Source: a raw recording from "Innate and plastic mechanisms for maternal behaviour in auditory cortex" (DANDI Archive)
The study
Isolated mouse pups emit ultrasonic distress calls, and virgin females can learn to retrieve them while co-housed with a mother and litter. The authors imaged calcium in excitatory or inhibitory neurons of female auditory cortex during pure tones, pup calls and calls morphed in tempo, to ask how much sensitivity to pup calls is innate and how experience and oxytocin shape it.

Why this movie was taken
It is one of many recordings made to compare responses across sounds, cell types and amounts of pup experience; it was not chosen for what it shows. One grey panel shows right auditory cortex in vivo in a pup-experienced (co-housed) C57BL/6 virgin female. A calcium indicator (not named) reports excitatory neurons; a cell brightens as calcium rises with firing. Pup calls with changed inter-syllable intervals were played, but sound times are not stored, so no change can be tied to a particular sound. The clip runs 0-58.62 s (230 frames, about 0.26 s apart), an excerpt of raw frames 496-729 of 2020. A 5-frame (1.3 s) running mean and slight smoothing blur brief events; fine flickering grain is photon noise. Contrast is fixed; motion and bleaching are uncorrected. Scale is not recorded; the picture may be rotated or mirrored.

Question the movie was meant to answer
Do excitatory neurons in this field change brightness while tempo-morphed calls are played, and if so which cells, when and for how long?

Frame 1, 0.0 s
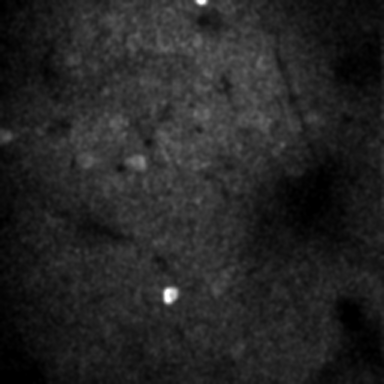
Most excitatory neurons in this patch of auditory cortex are at low calcium, the sparse state expected when few cells are firing enough to load the indicator. Their somata barely rise above the diffuse glow of the neuropil, the mesh of dendrites and axons between them. A few cells stand out: two moderately bright neighbours, another at the tissue's edge, and two very bright compact bodies. One frame cannot separate recent firing from strong indicator expression; the compact pair could also be overfilled or unhealthy cells, whose calcium often stays high. The dark streaks and small gaps are probably blood vessels, which lack indicator, and the broad dark zones are probably shadows of larger vessels above.

When such a neuron spikes, voltage-gated channels admit calcium, which binds the indicator; pumps and buffers then clear it over a second or so. In other work, auditory excitatory cells answer sounds sparsely, under tight control by local inhibitory neurons. This female has lived with pups, experience thought to reshape that balance and broaden responses to calls of varied tempo. The recording probes which cells respond when inter-syllable intervals change. Sound times are missing, so this frame is only a reference, not necessarily a silent baseline.

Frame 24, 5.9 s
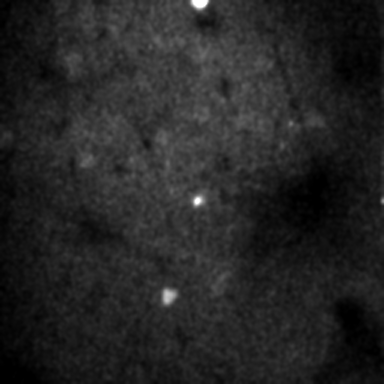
One excitatory neuron is probably recovering from a burst of firing: the brighter of the two neighbours falls to near background by about 2 s, while nearby vessel outlines stay sharp. By 3 s only a faint ring remains, as expected when indicator fills the cytoplasm but not the nucleus. Its glow at the start was therefore mostly calcium, not strong expression. Pumps clearing calcium and the indicator releasing it would give this decay.

Two more cells probably fire in turn. The cell at the tissue's edge brightens from about 1.5 s, peaks near 2.6 s and fades. The lower bright body dims from the start, then climbs again from about 3 s to a peak near 4 s, while the thin vessel is still distinct. Such rises and falls suit bursts better than a cell whose calcium simply stays high.

A small compact body midway between the recovering neuron and the lower bright body appears by about 2.5 s and climbs until now. Its rise begins before the tissue moves, which favours calcium. From about 4.2 s, however, the thin vessel fades, more of the upper bright body enters view and the lower one changes shape, so refocusing probably adds to the later part. Most other neurons stay quiet.

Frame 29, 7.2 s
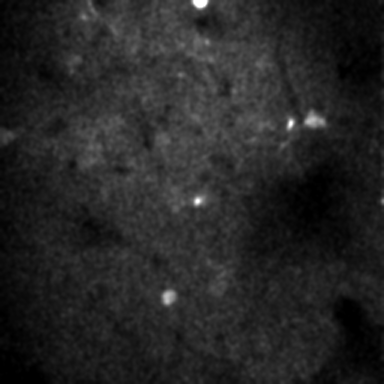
A pyramidal-shaped excitatory neuron beside the large dark zone may have fired a burst, its soma rising from barely visible to clearly bright by about 6.9 s and then levelling off. A small compact structure next to it, possibly a dendrite cut in cross-section or part of another cell, brightens in step, and a thin oblique process below becomes clearer. Spikes spreading back into dendrites could load soma and processes together. The running mean would stretch a sudden calcium rise into a climb this long.

Tissue movement is a serious rival. The thin vessel leading toward the pair sharpens over the same second, fine processes emerge at the tissue's far edge, and the lower bright body becomes rounder. The midway compact body stays bright, so the focal plane has not simply reversed its earlier shift. Firing and refocusing may both contribute. Most other somata stay near background, so there is no population-wide response.

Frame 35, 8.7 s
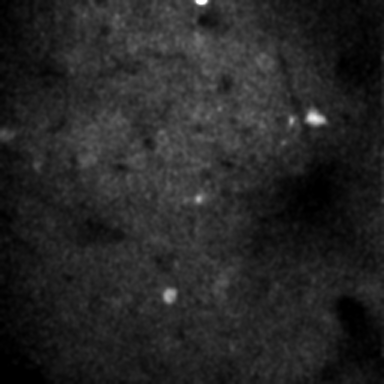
The tissue is probably sliding to a different depth, so most brightness changes here cannot be read as firing. From about 7.7 s the small structure beside the pyramidal-shaped neuron, the oblique process below it and the midway compact body all dim, while the fine processes at the tissue's far edge vanish. Meanwhile faint ring-like somata emerge near the thin vessel and in mid-field, some small dark gaps sharpen, and the upper bright body slips further out of view. Calcium clearance alone would not rearrange vessels and cells together.

The pyramidal-shaped neuron does the opposite, growing brighter and more compact after about 7.9 s. Renewed firing could add calcium, but its changing outline suggests that a thicker part of the soma is entering focus. Its parting from its neighbour weakens my earlier idea of a shared burst, though thin dendrites can clear calcium faster than somata. The lower bright body stays nearly steady, and no broad population response appears.

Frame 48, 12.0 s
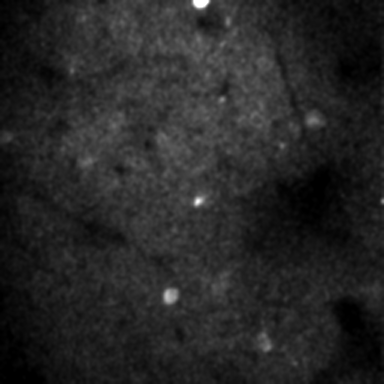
The pyramidal-shaped neuron is probably clearing calcium after firing while the tissue also keeps drifting. Its soma stays bright until about 9.7 s, then dims over roughly two seconds to a faint, rounder patch, a pace that suits calcium being pumped out and the indicator releasing it. Yet clearance alone would not turn an angular soma round, and the thin vessel beside it sharpens and lengthens as the neuron fades. The small neighbouring structure faded earlier, by about 10 s.

The midway compact body brightens from about 10.2 s and becomes elongated, while the upper bright body slides back into view; both fit another shift in focal plane.

A separate neuron in the lower tissue, near the dark vessel, is barely visible at 11.5 s and distinct by 12.0 s. This quick, local rise could be the start of a burst, but it needs a decay with steady surroundings to be convincing. Most other somata stay near background, so activity remains sparse at best.

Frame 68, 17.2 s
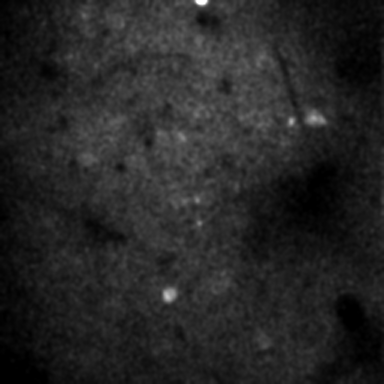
The neuron in the lower tissue probably completes a burst. It peaks near 12.8 s, with a dimmer centre that suggests a nucleus lacking indicator and thin, possibly dendritic processes briefly visible nearby. It then fades over about four seconds. This fast rise and slower fall is the asymmetry expected when spikes admit calcium quickly and pumps clear it gradually.

The lower bright body follows almost the same course, more than doubling by 12.8 s and then fading slowly. The tissue does shift briefly near 12.3 s and may sharpen both peaks, but it hardly moves from about 13.5 s while both cells keep dimming, so two real bursts close together are more likely than refocusing alone.

The pyramidal-shaped neuron stays dim until about 16.4 s, then brightens sharply by 17.2 s alongside its small neighbour. The thin vessel beside them is already distinct before this rise, so firing is more plausible here than in the earlier episode. Their second joint rise revives the idea of shared activity that I had weakened, though refocusing could also repeat.

Brief, small calcium rises appear elsewhere: a point at the tissue's upper edge peaks near 14.1 s, and a small mid-field structure near 16.4 s. The midway compact body fades from 12 s to 15.4 s, leaving small points that may be processes. Most other somata remain quiet.

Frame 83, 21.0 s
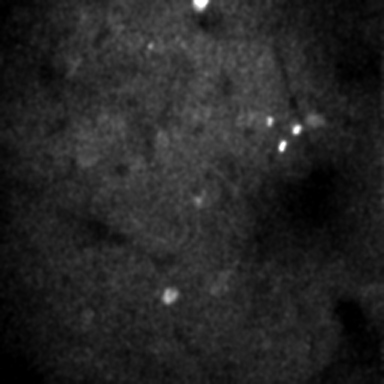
Three compact structures beside the pyramidal-shaped neuron are probably branches of one dendritic tree flooding with calcium together. All three are faint at 19.7 s and bright by 20.5 s, while the thin vessel and small gaps stay sharp, so firing or a dendritic calcium spike is more likely than refocusing. They are much smaller than a soma, and a shared parent cell outside this plane would explain the synchrony, though no connection is visible. By 21.0 s several gaps blur and more of the upper bright body enters view, so movement may add to their further brightening and elongation.

The lower bright body probably bursts again: it rises from about 17.8 s, peaks near 19.2 s and has lost most of that gain by 21.0 s, with the tissue nearly still through 20.5 s. Repeated bursting argues against steadily raised calcium in this cell.

The pyramidal-shaped neuron stays bright to about 18.9 s, then dims over two seconds, mostly before the late shift, as expected for calcium clearance. Its small neighbour had faded by 18.4 s, so shared activity remains unproven.

A point-like process in the upper tissue flashes from about 18.4 s, peaking near 19.5 s, and a small soma in the lower tissue rises until 20 s and fades. Activity remains sparse and scattered.

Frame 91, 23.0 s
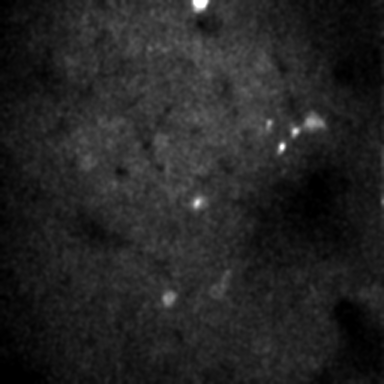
The three presumed dendritic branches hold high calcium for over a second, then dim together as the tissue shifts depth again. All three stay bright through 22.3 s, longer than a single brief spike would usually keep them lit, so repeated spikes or a prolonged dendritic calcium event is likely. Their matched timing still suits a shared parent cell, but does not prove one.

Between 22.3 and 22.8 s they fade and stretch in a similar direction, while the thin vessel blurs and gaps elsewhere sharpen. Calcium may be clearing, but this drop cannot be used to time it. Their rounding and re-stretching suggests that the plane cuts slanted branches at changing levels.

Over the same half second, the pyramidal-shaped neuron regains its bright angular outline and the midway compact body brightens. A faint ring-like soma beside the lower bright body also shows a process, perhaps its dendrite. Such coordinated changes point mainly to refocusing, although new firing could contribute. There is still no population-wide response.

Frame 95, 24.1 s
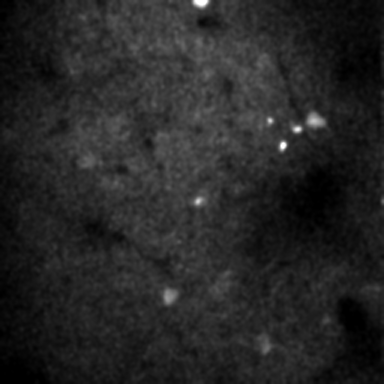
The three presumed dendritic branches probably still hold high calcium, and their dimming after 22.3 s now looks mostly like movement rather than clearance. They are weakest and most stretched near 23.6 s, especially the one farthest from the pyramidal-shaped neuron, then become compact and bright again by 24.1 s as the thin vessel beside them sharpens. The plane has apparently returned toward its earlier depth. Elevated calcium since about 20.5 s would suit repeated spikes or a prolonged dendritic event, but a new burst during the shift cannot be excluded.

The pyramidal-shaped neuron stays bright throughout. The midway compact body dims, the ring-like soma loses its distinct process, and the lower bright body becomes more angular, all consistent with the same shift.

A soma in the lower tissue, near the dark vessel, brightens steadily from a faint ring at 23.3 s. It may be starting to fire, yet its changing shape leaves refocusing open. Most other somata stay quiet.

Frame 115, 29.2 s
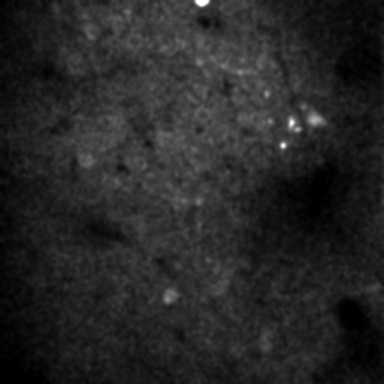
The three presumed dendritic branches are probably clearing calcium after another surge. All three brighten between 24.1 and 24.8 s, stay bright through 25.9 s, then dim over about three seconds while the thin vessel beside them stays distinct through 28.4 s. That steady landmark makes this a more convincing decay than their earlier fading, and the second surge suggests repeated bursts rather than one continuous event. The branches do not fade equally: the one farthest from the pyramidal-shaped neuron nearly disappears, while the lowest remains bright, perhaps because thinner branches clear faster or the plane has tilted.

The pyramidal-shaped neuron dims as they peak and recovers by 28.4 s as they fade, arguing against it being their parent. Its own small neighbour, seen near 7 s and 17 s, returns between it and the branches. Both begin rising near 27 s, with the vessel still distinct, and the neighbour keeps climbing to 29.2 s. This third joint rise favours shared activity, though not a shared cell.

The midway compact body seems to join a beaded line by 26.6 s, which then fades. In the lower tissue, the soma near the dark vessel peaks about 24.3 s, fades, and rises weakly again near 28.4 s; another soma nearby brightens weakly around 27 s.

By 29.2 s a curved process and several ring-like somata emerge as the vessel blurs, so either a slight depth shift or calcium in that process could reveal them.

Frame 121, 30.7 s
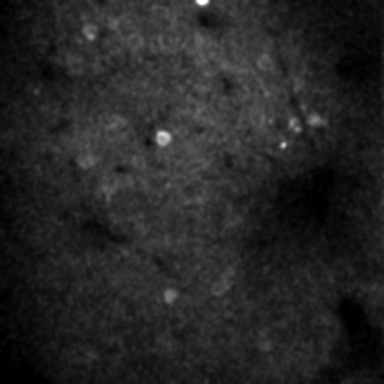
A mid-field excitatory neuron probably fires a strong burst, the clearest onset so far. Its soma is lost in the neuropil at 29.7 s, stands out as a complete ring at 29.9 s, and keeps brightening to 30.7 s without changing size. The dimmer centre is probably the nucleus, which lacks indicator. Spikes opening calcium channels would give this step, with the running mean stretching it into a climb. The dark gap beside the cell stays in place, and the lower bright body is nearly steady, which favours firing. Its decay should settle this.

The focal plane is still drifting, because the thin vessel sharpens and lengthens while the curved process fades after 29.9 s. The slower brightening of a ring-like soma in the upper tissue is therefore ambiguous, as is the gradual dimming of the pyramidal-shaped neuron and the compact structures beside it, although those may also be clearing calcium. Most other somata stay quiet, so the burst is not part of a population-wide response.

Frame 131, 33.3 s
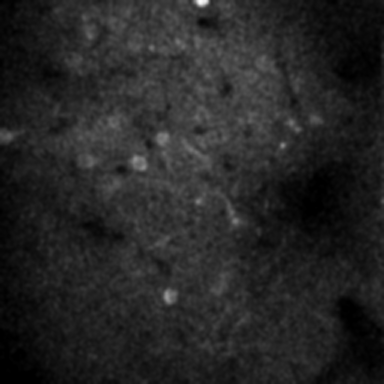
The mid-field neuron is clearing the calcium from its burst, which supports my reading of its onset as firing. Its soma peaks near 31 s and fades over about 2.5 s, keeping its place and size beside the same dark gap. Quick entry through calcium channels, then slower pumping and indicator release, would give this asymmetry.

A nearby neuron probably begins its own burst. It is the brighter of the two neighbours that was recovering at the start, so the same cell fires again after some 30 s of near silence. It is faint at 32.0 s, a distinct ring by 32.5 s, and brighter still at 33.3 s. The thin vessel remains sharp through 32.8 s, so refocusing is less likely to explain this rise. Its onset comes about two seconds after the first cell's, so the two are not firing in step. The edge cell that brightened near 2.6 s lights up again over the same half second; whether they share an input cannot be told.

Several thin processes, probably dendrites or axons, emerge from about 32.8 s and are clearest at 33.3 s as the vessel fades. A slight depth shift could reveal them, but the tissue is nearly still sideways, so calcium in the processes remains possible. The presumed dendritic branches keep dimming.

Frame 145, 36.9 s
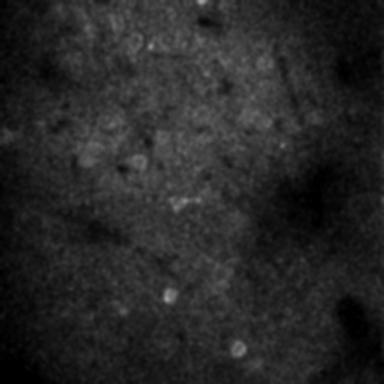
A neuron in the lower tissue, well away from the earlier mid-field cells, probably begins a burst. Its soma is invisible through 35.6 s, faint at 36.3 s and a complete bright ring by 36.9 s, as expected when spikes load the cytoplasm with calcium around an indicator-free nucleus. It brightened weakly near 27 s too. The lower bright body hardly changes across this rise, but a faint structure appears beside the ring, so refocusing stays possible until a decay is seen.

The neuron whose burst began near 32.5 s peaks by about 33.8 s and dims by 35.1 s, consistent with calcium clearance. It partly recovers by 36.3 s, from either renewed firing or movement. The edge cell also fades by about 35 s.

The ring-like soma at the tissue's upper edge and the point-like process that flashed near 19.5 s both peak near 34.5 s, then dim. They may share activity, but thin processes elsewhere vanish as the thin vessel lengthens, so the plane may be shifting too.

The midway compact body brightens about fourfold from 33 s to 34.3 s and fades by 36.3 s, a time course that suits its own calcium rise. A beaded line beside it lights up only as it dims, which weakens the idea that they belong to one process.

The upper bright body loses most of its brightness between about 33 and 36 s. It had stayed bright when the tissue sat at similar sideways positions, so falling calcium or a change of depth is more likely than leaving the field.

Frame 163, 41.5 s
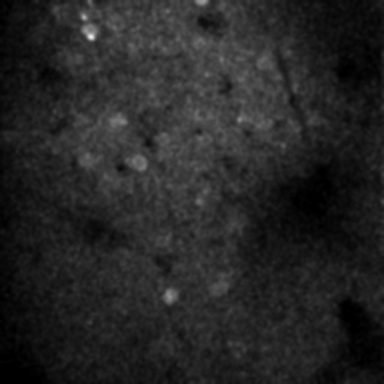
A neuron at the upper edge of the tissue probably starts a strong burst: it is indistinct at 40.7 s, yet by 41.5 s its soma, one especially bright spot on it and a small point beyond it are among the brightest structures here. It is the soma that brightened weakly near 30 and 34.6 s. The point may be its dendrite, loaded with calcium by the same spikes. The thin vessel is sharp before and during this rise, which favours firing, although the decay is still unseen.

The lower-tissue neuron now shows its decay, supporting a burst: its ring stays bright through 38.4 s, then fades within about 1.5 s while the lower bright body holds steady. A smaller structure across the lower tissue peaks and fades with it, from coincident firing or slight movement.

A point-like process rises from about 39.9 s, peaks near 41 s and is dimming by 41.5 s, perhaps a brief local calcium rise. The mid-field neuron that fired near 32.5 s brightens again from about 38 s, peaks near 38.9 s and falls within a second. Fine processes appear then too, but the tissue barely moves sideways, so renewed firing is the likelier reading. Activity remains scattered and out of step.

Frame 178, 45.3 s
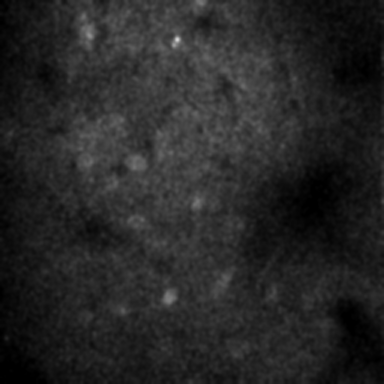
The neuron at the tissue's upper edge is probably clearing calcium after its burst, supplying the decay I was waiting for. Its soma and the small point beyond it stay very bright through 42.7 s, then fade together by 44.5 s while the thin vessel remains sharp. That shared time course suits spikes loading a soma and its own dendrite, with pumps then removing the calcium. Its blurred, stretched outline at 45.3 s is less informative, because the tissue shifts again.

Another excitatory neuron, in the upper mid-field, probably fires a brief burst at nearly the same time: it brightens from about 41.3 s, peaks near 42.4 s and has lost most of its gain by 43.3 s, with the vessel steady. Its rise overlaps the upper-edge neuron's, so the two may share input, but one coincidence cannot show it.

A pair of tiny points in the upper tissue probably marks a local calcium rise in a process. One is faint at 44.0 s and intense by 44.5 s, before the vessel fades; the second stands out only by 45.3 s, so refocusing may have revealed it.

The mid-field neuron that fired near 39 s dims after 42.0 s and partly recovers from 44.5 s, perhaps firing again. The faint ring-like soma and thin processes appearing lower down at 45.3 s, as the vessel disappears, point to movement, not widespread activity.

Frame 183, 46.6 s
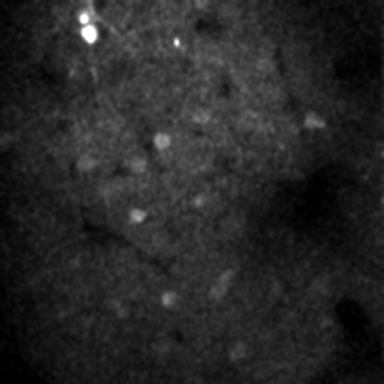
The neuron at the tissue's upper edge is probably firing a second, strong burst. Its blurred soma begins to brighten at 45.8 s, and by 46.1 s the soma and the neighbouring spot are intense, with fine processes around them that may be its dendrites loaded by the same spikes.

The mid-field neuron that burst at 29.9 s probably fires again: beside its dark gap, it rises from a hint at 46.1 s to a clear ring at 46.3 s, then fills in by 46.6 s. A different ring-like soma, lower down, brightened earlier, from about 45.4 s, while the thin vessel was still blurred. These staggered rises suggest loosely clustered firing, yet the vessel and gaps sharpen from 46.1 s as the tissue returns from a large shift, so refocusing contributes. It probably explains much of the pyramidal-shaped neuron's return beside that vessel. Decays must decide. The neuron that fired near 32.5 and 39 s shows no new burst, and most somata stay quiet.

The pair of points in the upper tissue merges into one lasting bright point, so I probably mistook one process, averaged across tissue movement, for two.

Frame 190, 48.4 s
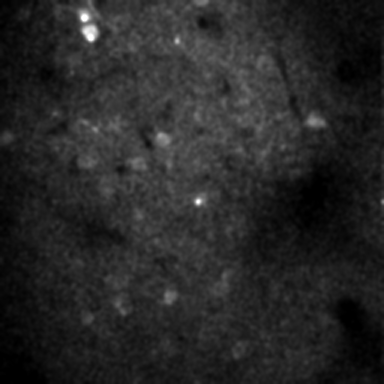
The mid-field neuron is probably clearing calcium after its second burst. Its soma peaks around 47.1-47.4 s, then dims through 48.4 s while keeping much the same size and place. That gives its earlier rise the decay I was waiting for, although the gap beside it lengthens from 47.9 s, so the plane is shifting too. The upper-edge neuron and its neighbouring spot also dim, mostly after 47.6 s, as pumping would produce after their second burst.

The soma near a dark oblique vessel, which peaked at about 46.3 s, falls to half by 47.6 s and is faint by 48.4 s. That vessel blurs between 47.1 and 47.6 s, so defocus may contribute, but the smooth fall across and beyond that half second suits calcium clearance.

The midway compact body, much smaller than a soma, brightens steadily from about 47.4 s and is intense by 48.4 s. It may be a dendrite in cross-section gaining calcium again, as it did near 34 s, but a thin process emerges elsewhere and the thin vessel sharpens over the same period, leaving refocusing open. The pyramidal-shaped neuron brightens until about 47.4 s as that vessel sharpens, then changes little, so firing and refocusing cannot be separated there. Activity remains scattered.

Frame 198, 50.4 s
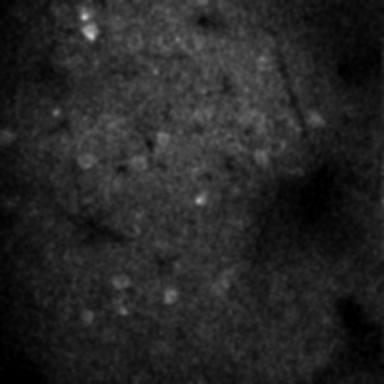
Two excitatory neurons probably fire brief bursts almost together. One, beside the large dark zone, rises from a faint hint at 48.6 s to a distinct soma by 49.1 s, with thin processes above and below that may be its dendrites filled by the same spikes. The other, in the lower tissue, becomes a clear ring over the same half second. Both peak around 49.1-49.7 s and dim by 50.4 s, as calcium clearance would produce, but their partial decays do not prove shared input. Two other lower-tissue cells, including the small soma that rose near 20 s, are weakly lit over the same seconds. With the upper-edge and mid-field neurons still clearing, this is the closest to clustered activity so far, yet only a handful of cells take part.

The midway compact body, intense at 48.4 s, fades over about two seconds, supporting a real calcium rise, although a broader faint body emerges against it, so it may belong to a soma's edge. The mid-field neuron keeps clearing, thinning to a ring.

Movement still contributes: the thin vessel lengthens, and several faint ring-like somata appear together in the upper tissue, more likely refocused than newly active. The pyramidal-shaped neuron's dimming is therefore ambiguous.

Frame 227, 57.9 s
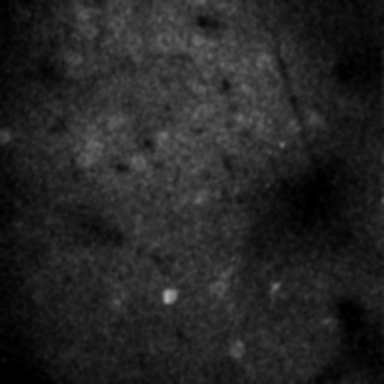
The lower bright body, plainly an excitatory neuron, probably fires one of the strongest bursts here. By about 51-53 s it has sunk to a dim soma only modestly above background. It then becomes an intense ring by 54.3 s, peaks near 55 s and dims through 57.9 s without moving or changing size much. The thin vessel blurs around 54.3 s, but the cell stays bright once it sharpens again, so calcium entry explains this better than refocusing. The fall takes longer than the rise, as pumping and indicator release would produce. This is the same cell that rose near 4, 13 and 19 s. Its low resting level, dim centre and repeated bursts argue against an overfilled or unhealthy cell.

The midway compact body returns as a bright point, peaking near 56.3 s, and nearly vanishes by 57.9 s, with the vessel distinct throughout. This suggests repeated calcium rises in a process or small part of a cell. The edge cell also brightens a third clear time, peaking near 56.6 s and then fading, and a thin process in the mid-field lights briefly around 55 s.

The upper-edge neuron loses its glow between 51.7 and 55.3 s, and the neuron beside the large dark zone is already lost by 51.7 s, completing its decay. The lower-tissue neuron that burst near 36.9 s reappears faintly with small processes by 57.9 s, so firing and refocusing remain unresolved. Activity stays sparse.

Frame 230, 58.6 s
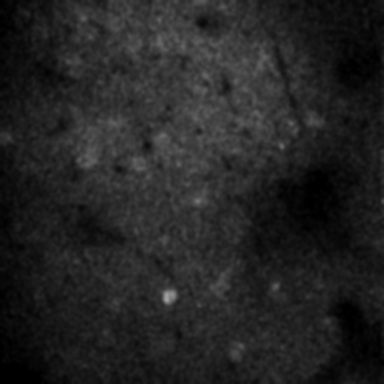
Little new firing is evident over this last fraction of a second, and the tissue mostly makes another small depth shift. In the lower tissue, a small structure loses its slanted process and shrinks to a faint point, a dim soma becomes patchier, and a short process beside the large vessel shadow fades. Calcium clearance could contribute. However, a ring-like soma in the upper tissue blurs away while small gaps in mid-field sharpen, which points to refocusing. The thin vessel and the lower bright body barely change, so the shift is slight or uneven. A second faint point near the vessel's end emerges too late to interpret.

Over the whole clip, individual excitatory neurons probably fired bursts lasting about one to four seconds, scattered and mostly out of step, with no population-wide response. Such sparse activity is typical of auditory cortex in other work, but without sound times none of it can be assigned to calls or their tempo.

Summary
Auditory cortex keeps most excitatory neurons quiet here while a few fire at scattered times, several of them repeatedly. Spikes open calcium channels, calcium binds the indicator and the soma brightens; pumping and indicator release then dim it more slowly. The brighter starting neighbour faded by 2 s and probably burst again near 32.5 and 38.9 s. The lower bright body is a neuron that rose near 4, 13, 19 and 55 s. The mid-field neuron burst at 29.9 s and probably again at 46.1 s, and the upper-edge neuron at 41.5 and 46.1 s. Lower-tissue neurons probably fired near 12, 36.9 and 49.1 s, and the edge cell brightened near 2.6, 32.5 and 56.6 s. Presumed dendrites beside the pyramidal-shaped neuron surged at 20.5 and 24.8 s. Tissue movement, sideways by up to about a fifth of a soma's width and also in depth, was largest at 21-24 and 45-48 s. The upper bright body dimmed between about 33 and 36 s. It stayed dim when the tissue later shifted in the direction that had brought more of it into view, so it did not simply leave. No population-wide response appeared.

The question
The movie answers this partly. Some excitatory neurons do change brightness, a few at a time, mostly for about one to four seconds; the densest stretch, near 48-49 s, still involves only a handful. The mid-field neuron's first burst is the best case: inconspicuous until 29.7 s, an intense ring at 30.7 s and mostly faded by 33.3 s, with the tissue nearly still. The upper-edge neuron (41.5-44.5 s) and the lower bright body (54.3-57.9 s) are also convincing. Changes in the pyramidal-shaped neuron are less certain, as the frame at 45.3 s shows: it is invisible while the thin vessel beside it is lost. In other work, about 5% of layer 2/3 auditory cortical neurons in sound-trained mice fire prolonged bursts to the learned sound (PMC7459331). Without sound times, nothing here shows that these bursts are of that kind, tuned to tempo or shaped by experience.

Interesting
1. Three small structures brightened together at 20.5 s and surged again at 24.8 s, then faded unequally. They may be branches of one dendritic tree. Synchrony is clear, shared origin uncertain, and their brightest moments are clipped, so peak shape cannot be read. Volumetric imaging with sparse labelling could trace a parent.

2. The lower bright body looked at first like an overfilled or unhealthy cell, but it sank to a dim soma by 51 s and then burst. Another recording that appears to show the same field in this mouse has it rising and falling several times too. A strongly active neuron is likelier, with fair confidence. Cell-attached recording or a calcium-independent second fluorophore could confirm it.

3. Two nearby mid-field neurons began bursts about two seconds apart (29.9 and 32.5 s). The first cell's next burst, at 46.1 s, was not followed by one in the second, and the second rose at 38.9 s alone. Chance or different sound preferences is therefore likelier than fixed sequential recruitment. Motion-corrected traces over many timed repeats, compared with silent trials, would test this.

